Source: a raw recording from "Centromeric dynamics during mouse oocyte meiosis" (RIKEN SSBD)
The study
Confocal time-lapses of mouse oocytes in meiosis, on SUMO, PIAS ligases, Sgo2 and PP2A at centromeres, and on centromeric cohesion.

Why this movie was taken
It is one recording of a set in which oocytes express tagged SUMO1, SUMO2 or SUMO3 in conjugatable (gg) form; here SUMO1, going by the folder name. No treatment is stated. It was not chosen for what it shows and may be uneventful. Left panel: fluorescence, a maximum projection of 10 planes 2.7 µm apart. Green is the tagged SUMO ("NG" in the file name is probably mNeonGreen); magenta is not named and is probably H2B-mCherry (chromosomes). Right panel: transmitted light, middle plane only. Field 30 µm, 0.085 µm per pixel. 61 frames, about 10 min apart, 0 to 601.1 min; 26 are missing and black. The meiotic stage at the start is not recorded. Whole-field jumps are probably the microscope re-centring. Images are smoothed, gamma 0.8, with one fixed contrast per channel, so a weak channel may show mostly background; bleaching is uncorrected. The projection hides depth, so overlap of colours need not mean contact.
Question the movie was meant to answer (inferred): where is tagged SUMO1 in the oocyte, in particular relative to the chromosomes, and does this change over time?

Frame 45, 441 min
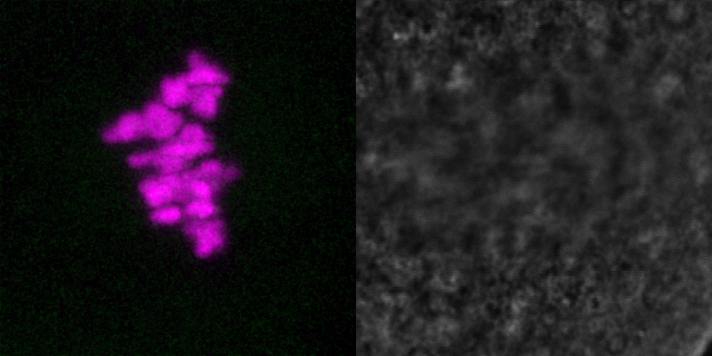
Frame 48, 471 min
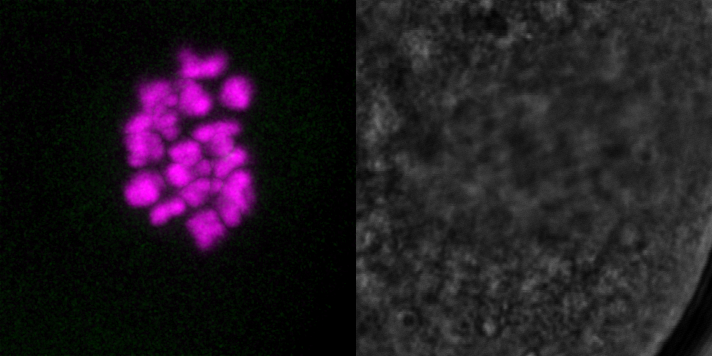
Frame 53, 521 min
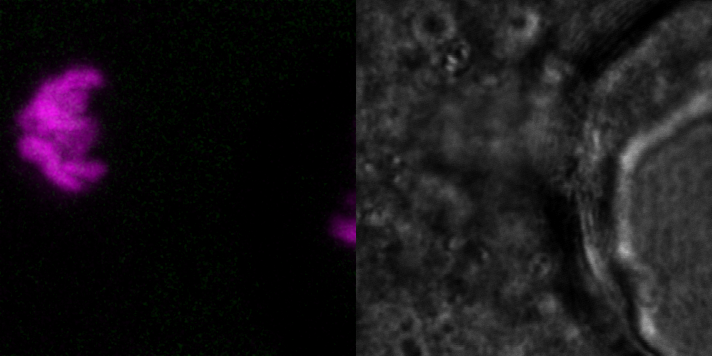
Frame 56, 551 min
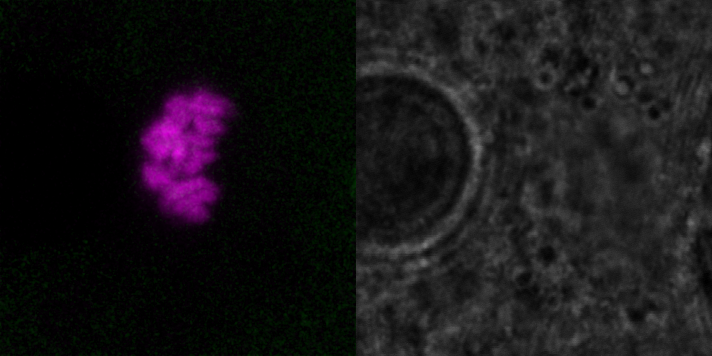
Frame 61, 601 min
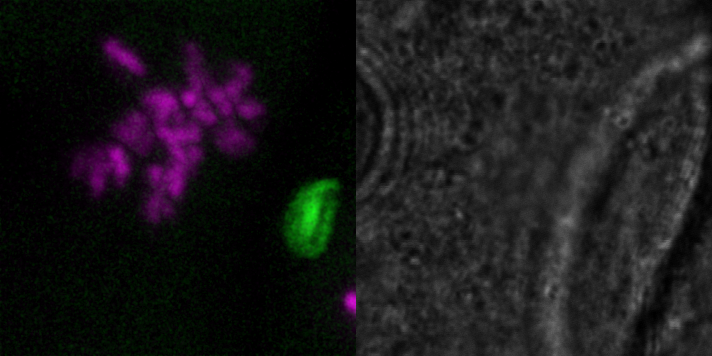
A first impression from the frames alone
Strongly SUMO1-rich, internally streaked, chromatin-free body is present on the polar-body side by 561 min; the visible division region was dark at 521 min. Seen: a lens-shaped body about 4 by 7 µm, far brighter than any SUMO1 signal since the germinal vesicle (GV), has lengthwise streaks and a brighter rim. No H2B signal fills it, and a compact chromatin spot lies several µm away. In transmitted light it falls within a flattened compartment outside the oocyte margin, probably the polar body or the space beside it. At 521 min the region between the two chromatin masses, including the cleft, was in view and dark in the SUMO1 channel. A fragment of the body is at the field edge at 561 min. Inference: it probably assembled, or filled with SUMO1, after the chromosomes had separated, rather than being carried from an early SUMO1-rich midzone. Candidates are a late midbody structure, stacked pore-bearing membrane (which could give streaks), or an import-competent nucleus-like compartment without chromosomes. Re-centring and depth limits mean it could also have moved into view.

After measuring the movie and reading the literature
SUMO collects between egg and polar body
In all five dividing mouse eggs that could be checked, fluorescently tagged SUMO protein gathered in a bright cap, arc or lens on the side of the small sister cell, in the best views exactly between the two cells, but what it is made of and why it forms are untested.

Untested first: no midbody marker, control fluorophore or uninjected oocyte was available, so what the body is made of, and why it forms, cannot be decided here.

When a mouse oocyte completes its first meiotic division, a midbody links it to the small polar body. The first reader saw a bright green body on the polar-body side late in one SUMO1 movie. It is real: a lens of 4.3 x 7.1 µm, mean green 101 against 8 around it, entering from the field edge and whole at 601 min. It lies 4 µm from condensed chromatin but carries faint red that follows the green, so it is not wholly without magenta.

The body appears in 5 of 5 oocytes that visibly divided, four with SUMO1 and one with SUMO2. The SUMO3 oocyte cannot test it. The SUMO2 movie gives the clearest order: nothing just after the chromosomes separate, a crescent about 20-50 min after separation began, in the seam between oocyte and polar body, a 4.5-fold rise in integrated signal from frame 47 to 52, a partial fall, then nothing visible at frames 60 and 62. A cup, crescent or arc is the first form in 3 of 5. The division region was in view without a body in 3 of 5 (L12, L4, L1) and partly in the main movie. L6 speaks against a clean absence: a spot lies between its separating chromosomes at frame 46. Disappearance is seen in only 2 of 5, and the main and L4 bodies last to the end.

Maximum projection could make separate objects overlap and hide depth, so contact, thickness and true disappearance are uncertain, and missing frames blur timing. It cannot by itself create a bright body at this place in five oocytes. Smoothing and gamma affect areas and red/green ratios. 

The nearest paper opened describes a midbody cap toward the polar body, formed by about 1 h after anaphase onset and resolved by 2 h 20, with a remnant between the cells (PMC10654508). Place, onset and early form fit; later size and persistence do not fit the cap alone. I therefore read it, at about 70%, as material on or filling the midbody region. The first reader's idea of late assembly or filling, with a midbody structure as one candidate, is partly supported; SUMO1 specificity is not.

Because that midbody makes and retains protein, simple trapping of injected reporters is a strong rival for the cause. Pore-bearing membrane (PMC4671610) is a minority view. What is left as new is tagged SUMO at this site; the source paper could not be opened and may already show it. Non-conjugatable SUMO, free mNeonGreen, MKLP1, lamin and nucleoporin staining, and endogenous SUMO would decide.

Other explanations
1. Non-specific trapping of injected reporters in the midbody compartment, about 40% as the reason for the brightness (a mechanism within the main explanation, not exclusive with it). For: the midbody is reported translationally active and its cap to hold back nascent protein (PMC10654508); SUMO1 and SUMO2 both accumulate; faint red follows green, and the red/green ratio of most L4 and L1 bodies (0.03-0.065) exceeds most early non-chromatin spots (about 0-0.02). Against: that ratio is distorted by nearby chromatin, gamma and clipping; L6 bodies are only 0.02; no control fluorophore.
2. Chromatin-free nuclear-like compartment or stacked pore-bearing membrane, about 15%. For: lens, streaks, rim; SUMO1-RanGAP1 sits on annulate lamellae (PMC4671610); L1 loses it as oocyte chromosomes disperse. Against: SUMO2 too; located in the seam; starts as cup or arc; no lamin or pore marker.
3. Ordinary polar-body nucleus, under 3%: polar-body chromosomes are seen separately in L4 and L12.
4. Only carried in by re-centring, under 5% overall. True for the main movie taken alone; L12 shows the junction before and during appearance.
5. Autofluorescent debris, about 7%: not tested in uninjected oocytes; five oocytes, same place and stage, argue against.
6. Display artefact or repeated frame, under 2%.

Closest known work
Nearest, PMC10654508 (opened): mouse oocyte meiotic midbody with a cap toward the polar body, formed by about 1 h after anaphase onset, resolved by 2 h 20, remnant between egg and polar body; translationally active. Same: species, place, stage, cup form. Differs: markers are MKLP1/RACGAP1, and the passages read do not mention SUMO. Left as new: tagged SUMO1 and SUMO2 there, and a larger, longer-lasting lens.
PMC11496499 (opened): endogenous SUMO-2/3 only on chromosomes at anaphase I, not midzone; telophase midbody not described in the passages read.
PMC4616058 (opened): SENP3 between separating chromosomes at anaphase/telophase I; SUMO-1 at spindles; no such body in the passages read.
PMC6679583 (opened): SUMO and central-spindle proteins in C. elegans oocyte anaphase I; other species, stage and structure.
PMC4671610 (opened): SUMO1-RanGAP1 at annulate lamellae; basis for rival 2 only.

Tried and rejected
Size increase in the main movie as growth: rejected, cut by the field edge in frames 57-60. Automatic distance to chromatin in L12 frames 52-56 (0.1 µm): rejected, because red in the body itself passes the chromatin threshold in that movie. Red signal as pure bleed-through: not secure, early spots mostly give lower ratios, but they lie near chromatin. Sudden breakdown in L1 between frames 54 and 55: not secure, the transmitted-light views register poorly (correlation 0.52) after a field shift, so it may have left the depth range. Disappearance in L12: better, its expected place stays in the field at frame 60 by registration, but that registration is also weak (0.43). SUMO3 as negative control: rejected, had not finished dividing. A clean dark midzone in every oocyte: rejected because of L6 frame 46.

